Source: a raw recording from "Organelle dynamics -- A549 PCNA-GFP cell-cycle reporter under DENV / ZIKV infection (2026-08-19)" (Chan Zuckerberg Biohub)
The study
Live A549 human lung adenocarcinoma cells, endogenously tagged with PCNA-GFP, were left uninfected or infected with Dengue or Zika virus at MOI 5 (70,000 cells seeded per well) and imaged in 3D on a light-sheet and label-free microscope.

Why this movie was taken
It is one of 25 fields of the uninfected control well, filmed for comparison with the Dengue (B3) and Zika (B4) wells; it was not chosen for what it shows and may be uneventful. Left panel: PCNA fluorescence (white), a reporter of S-phase DNA replication foci. Right panel: label-free phase of the same field, one plane. There are 67 frames, 30 min apart, from 5 h to 38 h after the other wells were infected; 0.227 µm per pixel. Fluorescence is a projection that may not span the cells' whole depth, reduced in size, with gamma 0.55 and fixed contrast; the brightest parts can saturate. Bleaching, drift and focus are uncorrected. Virtual-stain channels are not shown, and no channel reports infection. Fields of one well can overlap, so they are not independent replicates.

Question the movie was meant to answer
How do the PCNA signal, nuclei and cell appearance behave over time in cells without virus?

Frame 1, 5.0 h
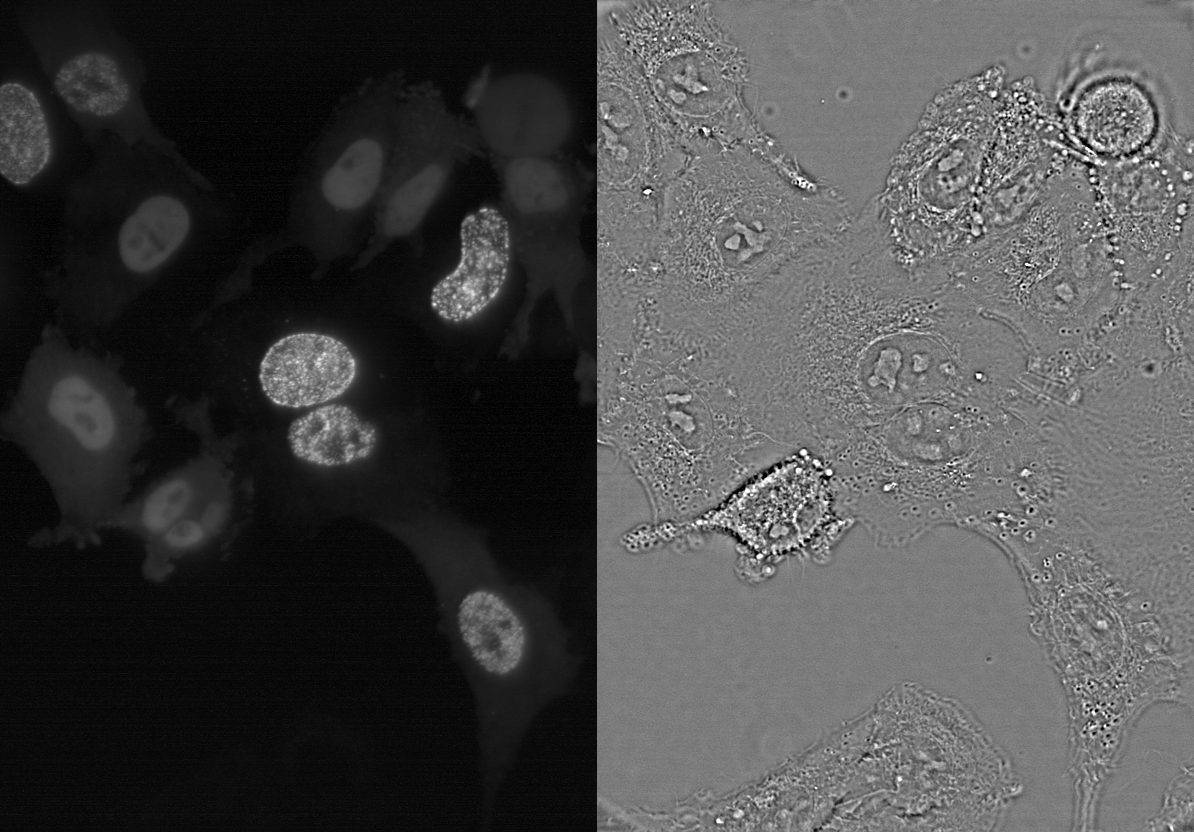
These A549 cells are an asynchronous, uninfected population, and PCNA-GFP lets each nucleus report where it is in the cell cycle. PCNA is the sliding clamp that encircles DNA and holds polymerases and other replication factors at the fork. In other cells, clusters of active forks appear as foci that change from many fine spots in early S phase, to the nuclear and nucleolar edges in mid S, to fewer, larger spots in late S (PMC3447815). Outside S phase PCNA is mostly diffuse, so G1 and G2 look alike in a single frame. The movie asks how this cycle and cell shape run without virus, as a baseline for the Dengue and Zika wells.

At 5 h, at least six nuclei are replicating DNA. The two abutting central nuclei both carry dense foci and may share one cytoplasm; the upper one's lined rim suggests mid S, and the bent nucleus nearby, with coarser foci, is probably mid to late S. Other nuclei hold smooth PCNA, excluded from nucleoli that phase also shows, so they are in G1 or G2. The rounded cell has dim PCNA throughout and no distinct nucleus, and a darker bar crosses it where aligned chromosomes probably exclude PCNA, so it is most likely in metaphase. Most others are flat and spread, apart from a small ruffling cell with a lobed nucleus.

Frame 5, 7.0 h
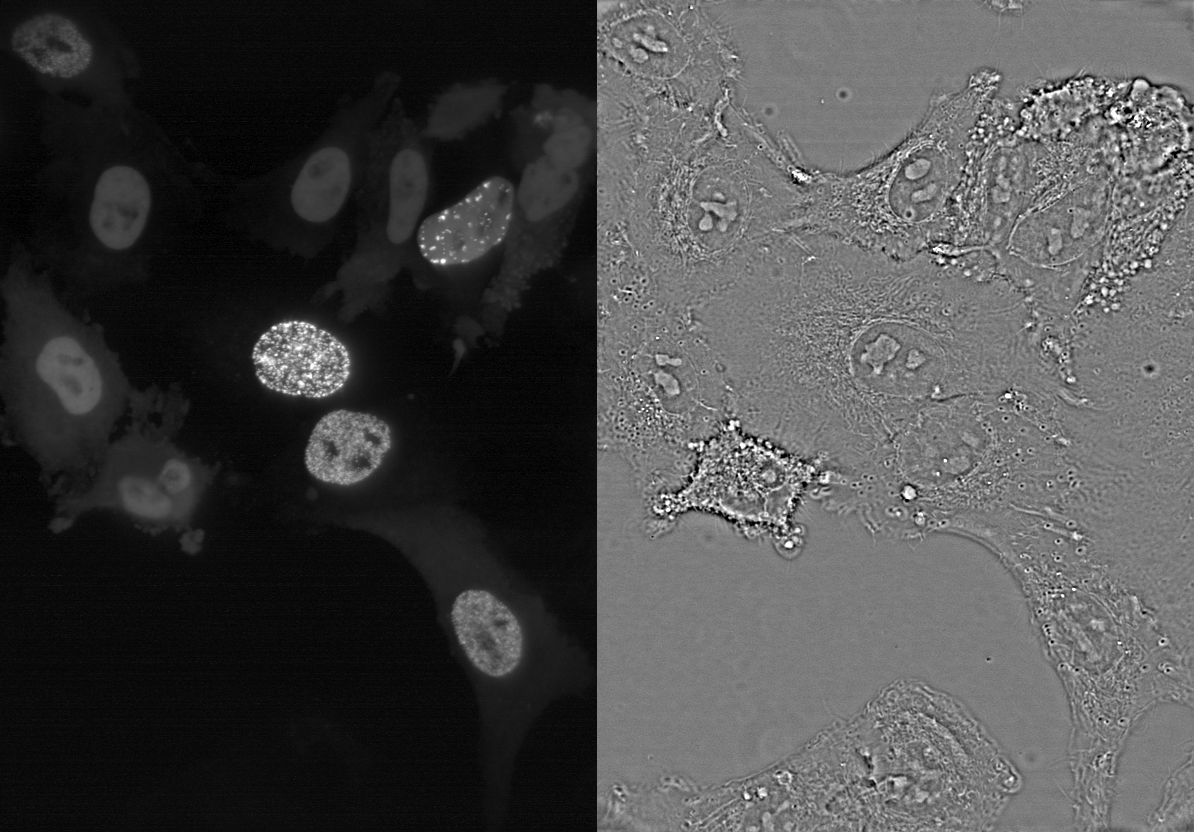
The rounded cell was in mitosis. By 5.5 h it had elongated with two parallel PCNA-poor bands, as expected of chromosome sets separating in anaphase. By 6.0 h it had parted into two dim bodies, and both are now blebbing and flattening beside their neighbours. This is division rather than death, although the re-forming daughter nuclei are hard to resolve because a neighbour with a lobed nucleus slides in from the field edge over one of them.

The bent nucleus is finishing S phase. Its foci first coarsen, then between 6.5 and 7.0 h most vanish, leaving a few large ones over a smooth PCNA background. As the last forks finish, clamps are probably unloaded from DNA into the diffuse nuclear pool, so the background rises without new synthesis. The remaining foci probably mark late-replicating heterochromatin.

The upper central nucleus moves into mid to late S as its foci sharpen and enlarge. The lower one keeps finer foci around clear nucleoli. Nuclei in one cytoplasm usually replicate in step, so these different patterns and the widening gap make two separate cells more likely than I suggested earlier. The smooth nuclei stay smooth, still in G1 or G2.

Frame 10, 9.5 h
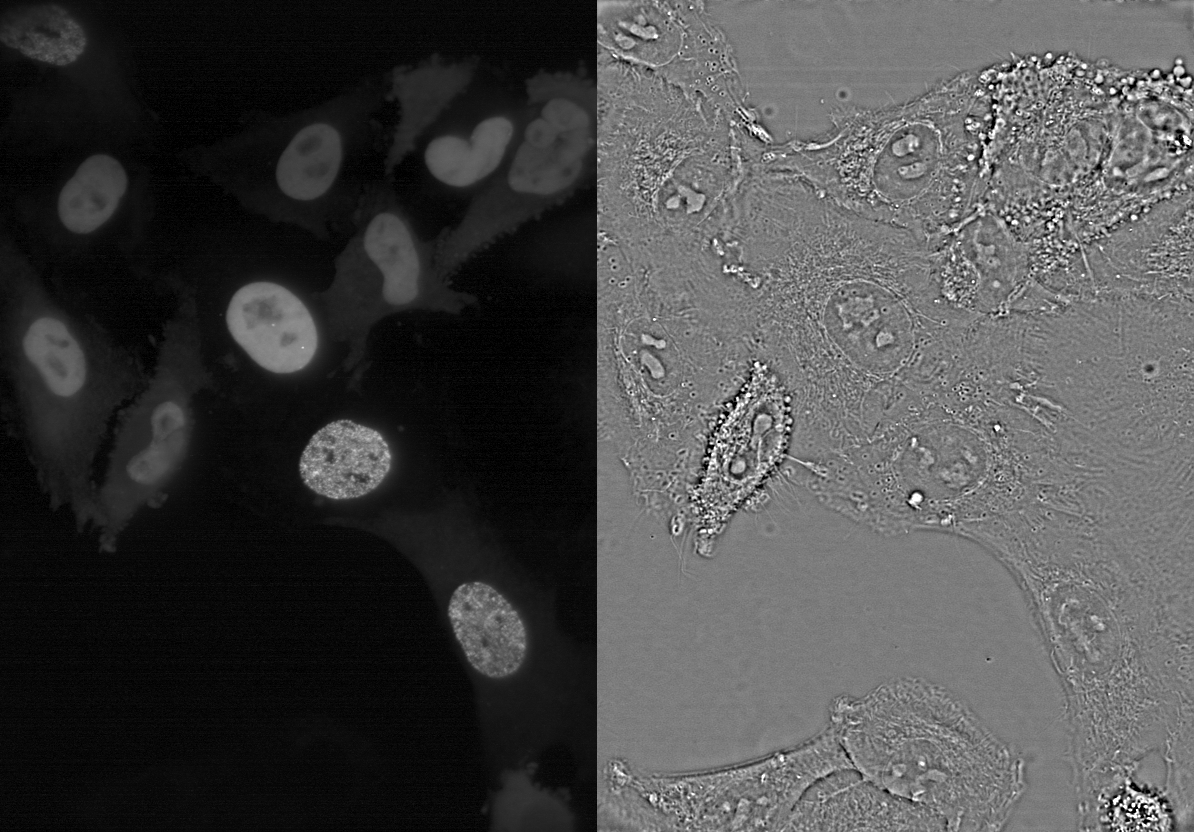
Two nuclei have now completed S phase in view, so their smooth PCNA can be read as G2 rather than G1. The bent nucleus lost nearly all its remaining foci by 7.5 h and stays smooth. The upper central nucleus follows about 2 h later: its foci merge into fewer, larger clusters until 8.5 h, thin to scattered spots by 9.0 h, and are almost gone by 9.5 h while the nucleoplasm brightens. The slow coarsening and abrupt loss fit late heterochromatin replication, then clamp unloading as the last forks terminate.

The lower central nucleus, moving farther from its neighbour, is still replicating, and its foci sharpen as it probably approaches mid S. The lower right nucleus keeps fine foci.

The small ruffling cell, already in interphase at 5 h, flattens into a spindle with a lobed, non-replicating nucleus. A rounded cell at the lower edge may be mitotic or detaching. The large cell nearby shows a nucleus in phase but almost no PCNA, so it cannot be staged.

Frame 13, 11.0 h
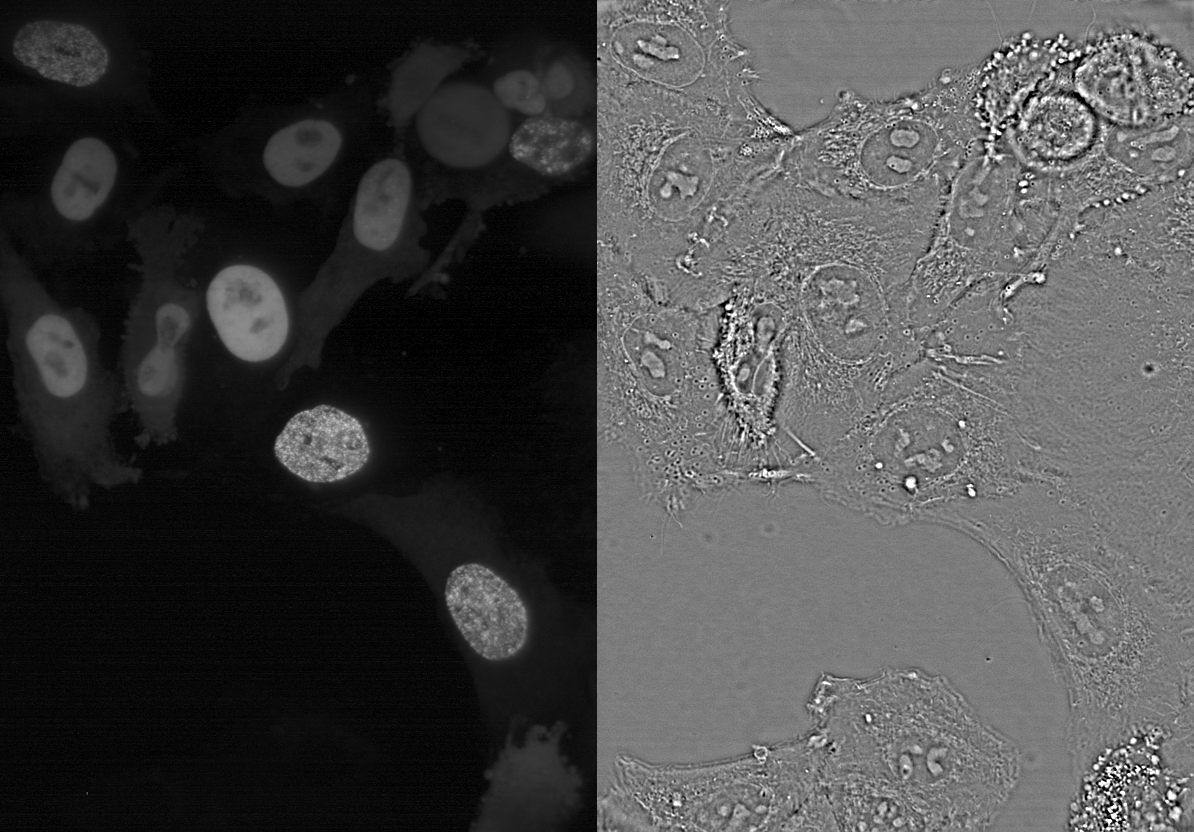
The cell with the bent nucleus has entered mitosis. Its PCNA was still confined to a smooth nucleus at 10.0 h and looked less crisp at 10.5 h. By 11.0 h the cell has rounded up and dim PCNA fills it, as expected when the nuclear envelope breaks down and releases the nuclear pool. A faint darker bar across it probably marks aligned chromosomes excluding PCNA, so it may be in metaphase. Rounding 3 to 4 h after its last foci vanished supports the G2 reading and gives a rough G2 length.

The nucleus beside it was in G1 and has just entered S phase. It is smooth at 9.5 h, shows faint spots at 10.0 h, bright foci at 10.5 h and coarse clusters by 11.0 h, as origins fire and clamps load. Its foci are clustered from the start, so coarse foci need not mean late S.

The upper central nucleus, which finished S about 2 h later, remains smooth, consistent with G2. The lower central nucleus keeps dense foci, so S phase continues, as it does in the lower right and upper left nuclei. The rounded cell at the lower edge spreads, arguing against detachment. The lobed spindle cell shortens, then elongates again as it migrates.

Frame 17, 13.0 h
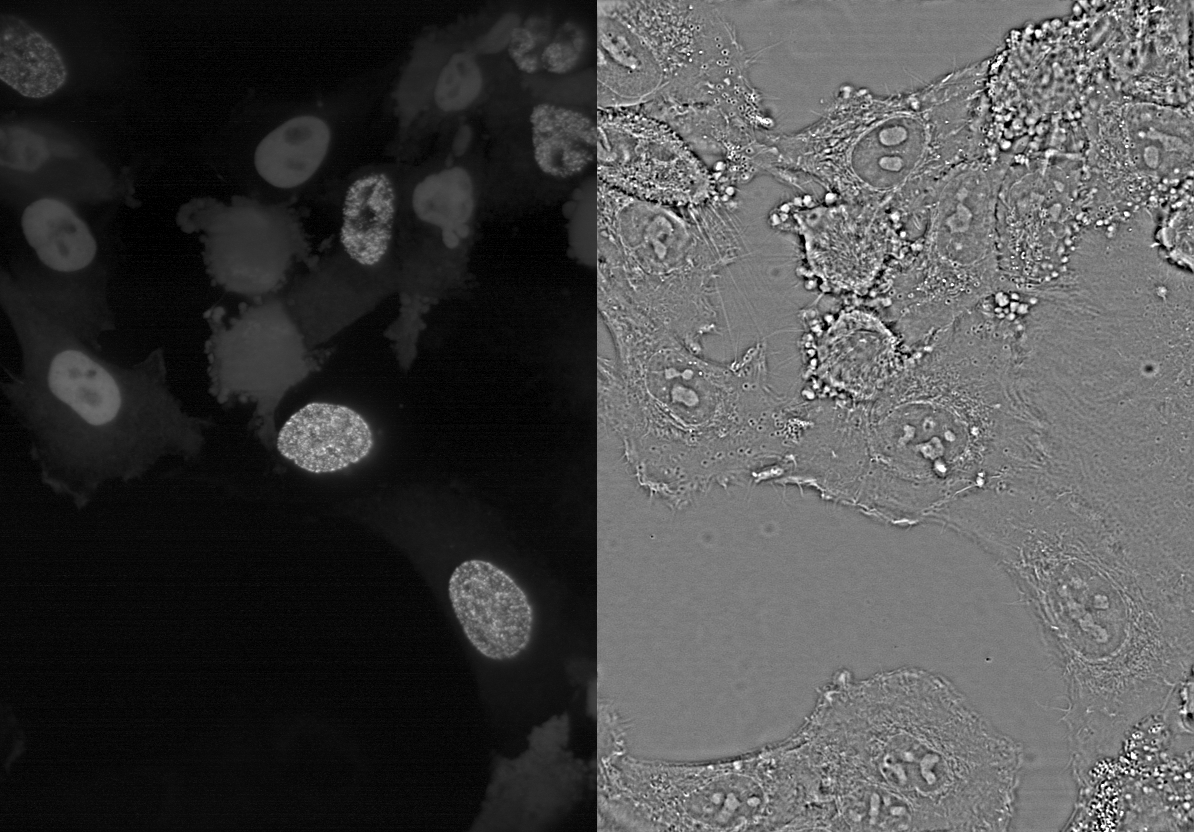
The upper central cell has divided, confirming that its smooth PCNA marked G2. Its nucleus is intact but rounder at 12.0 h, PCNA fills a rounded cell at 12.5 h, and two blebbing daughters lie there by 13.0 h. Mitotic rounding thus comes about 3 h after its last foci vanished, close to the bent-nucleus cell's G2. That cell had also divided by 11.5 h. From 12.0 h its two daughters re-concentrate PCNA in small, smooth nuclei, probably by nuclear import in early G1.

A smooth nucleus beside them was in G1: it fills with foci between 11.0 and 11.5 h, as origins fire and clamps load. The multilobed nucleus near the top also gains foci by 11.5 h, probably entering S. Their early foci are already clustered, as in the nucleus that entered S near 10.5 h.

The lower central nucleus is still replicating after at least 8 h. The lobed spindle cell migrates away and spreads.

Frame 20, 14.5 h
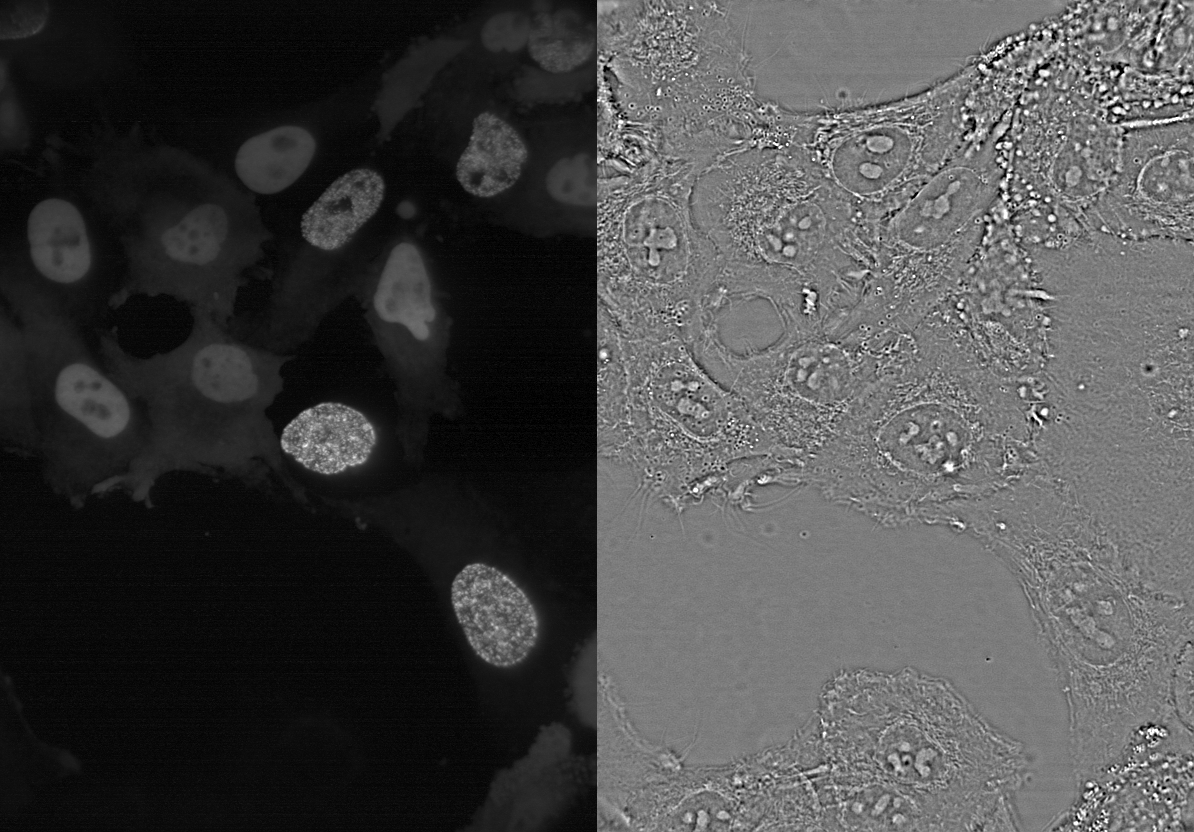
The two daughters of the upper central cell have left mitosis and are rebuilding interphase nuclei. At 13.0 h PCNA filled both blebbing bodies. By 13.5 h it began concentrating in two faint nuclei, and by 14.5 h these have clear margins and several PCNA-free nucleoli that phase also shows. Nuclear envelopes have probably resealed and are importing PCNA, while much still remains in the cytoplasm. With no foci, both fit early G1. Blebbing fades as the daughters spread toward their left neighbours, shrinking the gap between them to a round, cell-free hole.

The replicating nucleus just beside them changes from coarse to finer, more even foci, which favours early over late S, although it also turns and flattens. The lower central nucleus has now replicated for at least 9.5 h, still without the late thinning of foci.

The smooth, lobed nucleus to their right belongs to one of the bent-nucleus cell's two daughters, born near 11.5 h. It moves and tapers, probably squeezed as the cell migrates away from its sister. A small PCNA-positive body behind it may be a micronucleus or a cell fragment.

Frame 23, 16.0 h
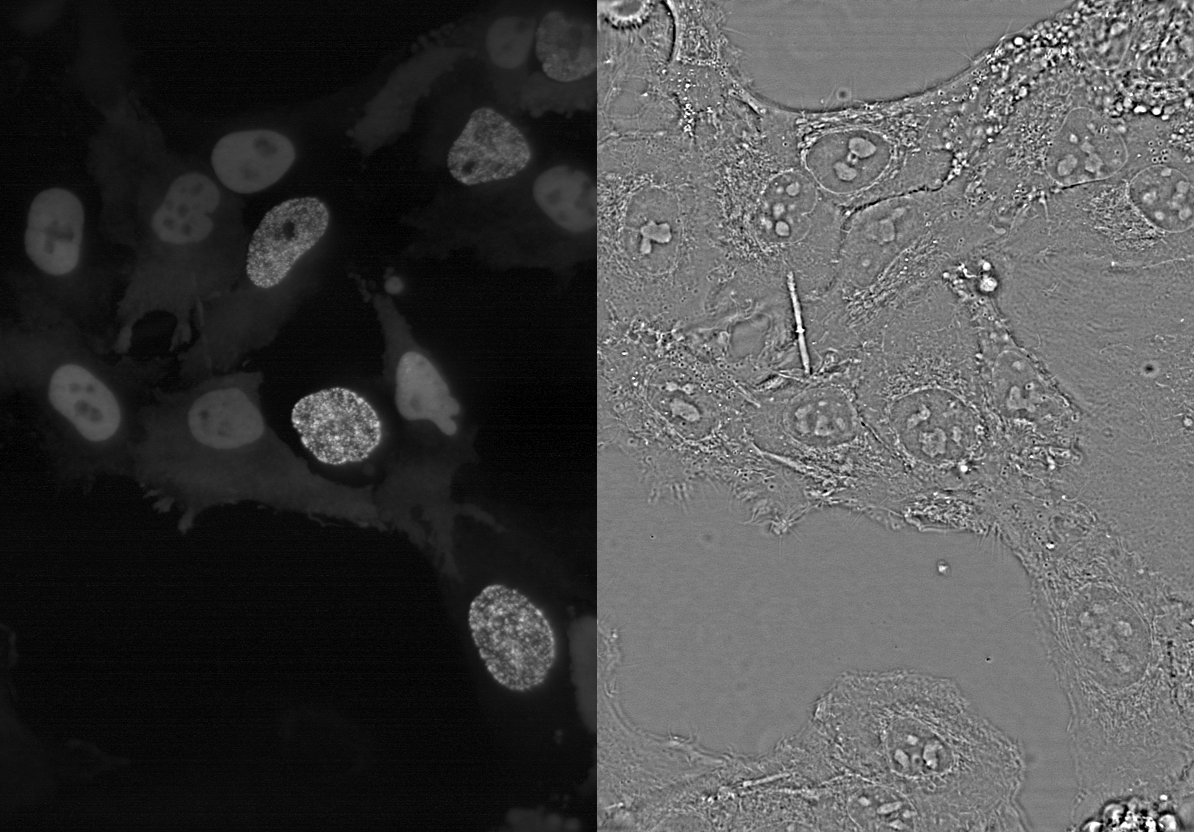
The two early-G1 daughters of the upper central cell are pulling apart while probably still joined by a cytokinetic bridge. A short, bright body between them in phase lengthens by 15.5 h into a taut rod pointing at both cells, with a faint PCNA counterpart, as expected of a stretched bridge with its midbody; a stiff fibre or debris could look similar, and no abscission is visible. Their nuclei enlarge and stay smooth. Cytoplasmic PCNA shows the lower daughter extending a broad lamella beneath the lower central cell, while protrusions fill much of the cell-free hole.

The lower central nucleus has now replicated for at least 11 h without late thinning of its foci. The lower right nucleus's foci look slightly coarser, perhaps approaching mid S.

The lobed cell migrates past it, drawing out a narrow tail. The small PCNA body stays with the blebs at the tail's tip, favouring a cytoplasmic fragment over a micronucleus. At the lower edge, the granular cell that had spread there pulls back into a blebbing mass by 15.0 h, so it is either dying or dividing partly out of view.

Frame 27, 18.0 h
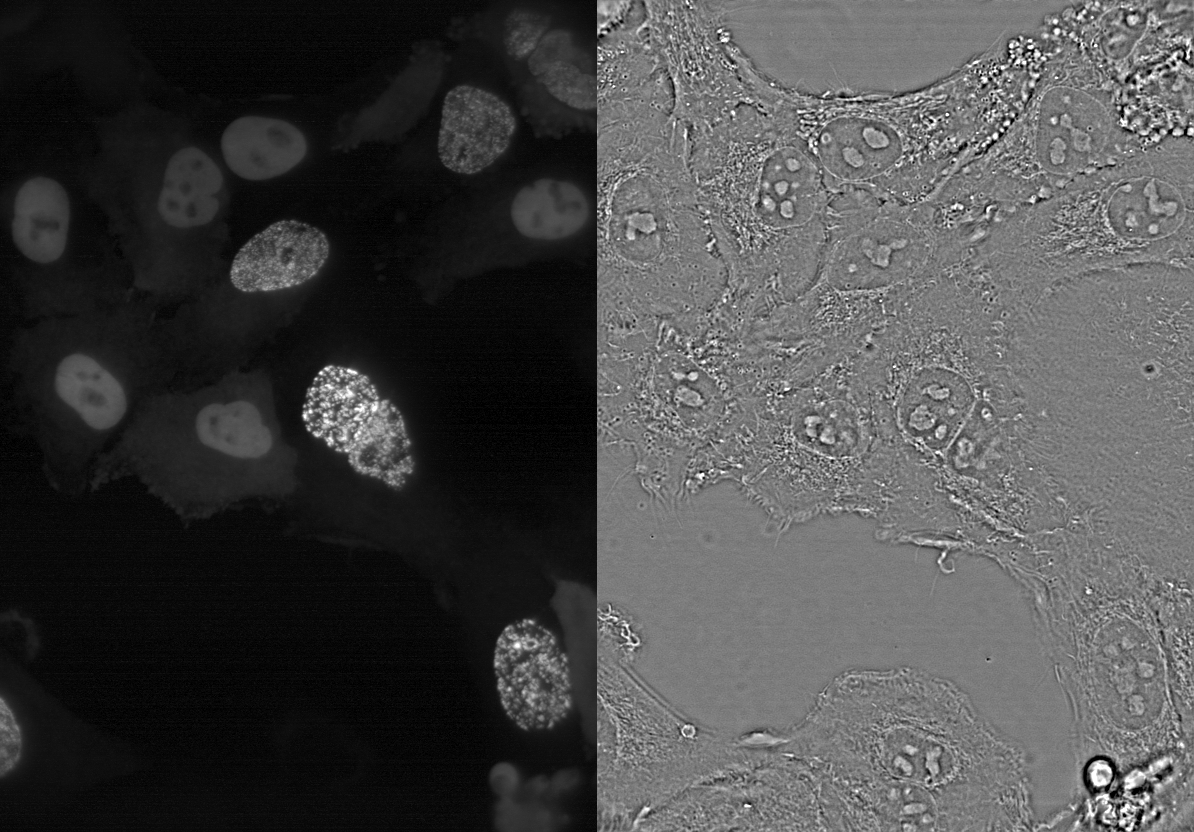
The lobed migrating cell has entered S phase, so its smooth PCNA marked G1. Its nucleus is even at 16.0 h, shows faint spots at 16.5 h and distinct foci by 17.0 h, and is densely dotted by 17.5 h, as clamps load onto newly fired origins. It was born when the bent-nucleus cell divided near 11.5 h, so its G1 lasted only about 5 h. Its probable sister, near the top edge, turns from smooth at 17.5 h to focal at 18.0 h, so the two begin replicating within about 1.5 h of each other. Meanwhile the lobed cell's tail thins and retracts, leaving the blebbed fragment behind, so the PCNA body there was not a micronucleus. Its nucleus now partly overlaps the lower central one in projection, but the different focal patterns show two nuclei.

The lower central nucleus, replicating for at least 13 h, now has larger, brighter foci; the lower right nucleus coarsens too, with ring-like clusters. Both are probably advancing through mid S.

The probable cytokinetic bridge persists until 17.5 h and is gone by 18.0 h, about 5 h after division. Abscission could explain this, though it may have left the focal plane. The blebbing cell at the lower edge swells into large, smooth, PCNA-filled blebs by 16.5 to 18.0 h, which suggests death rather than division.

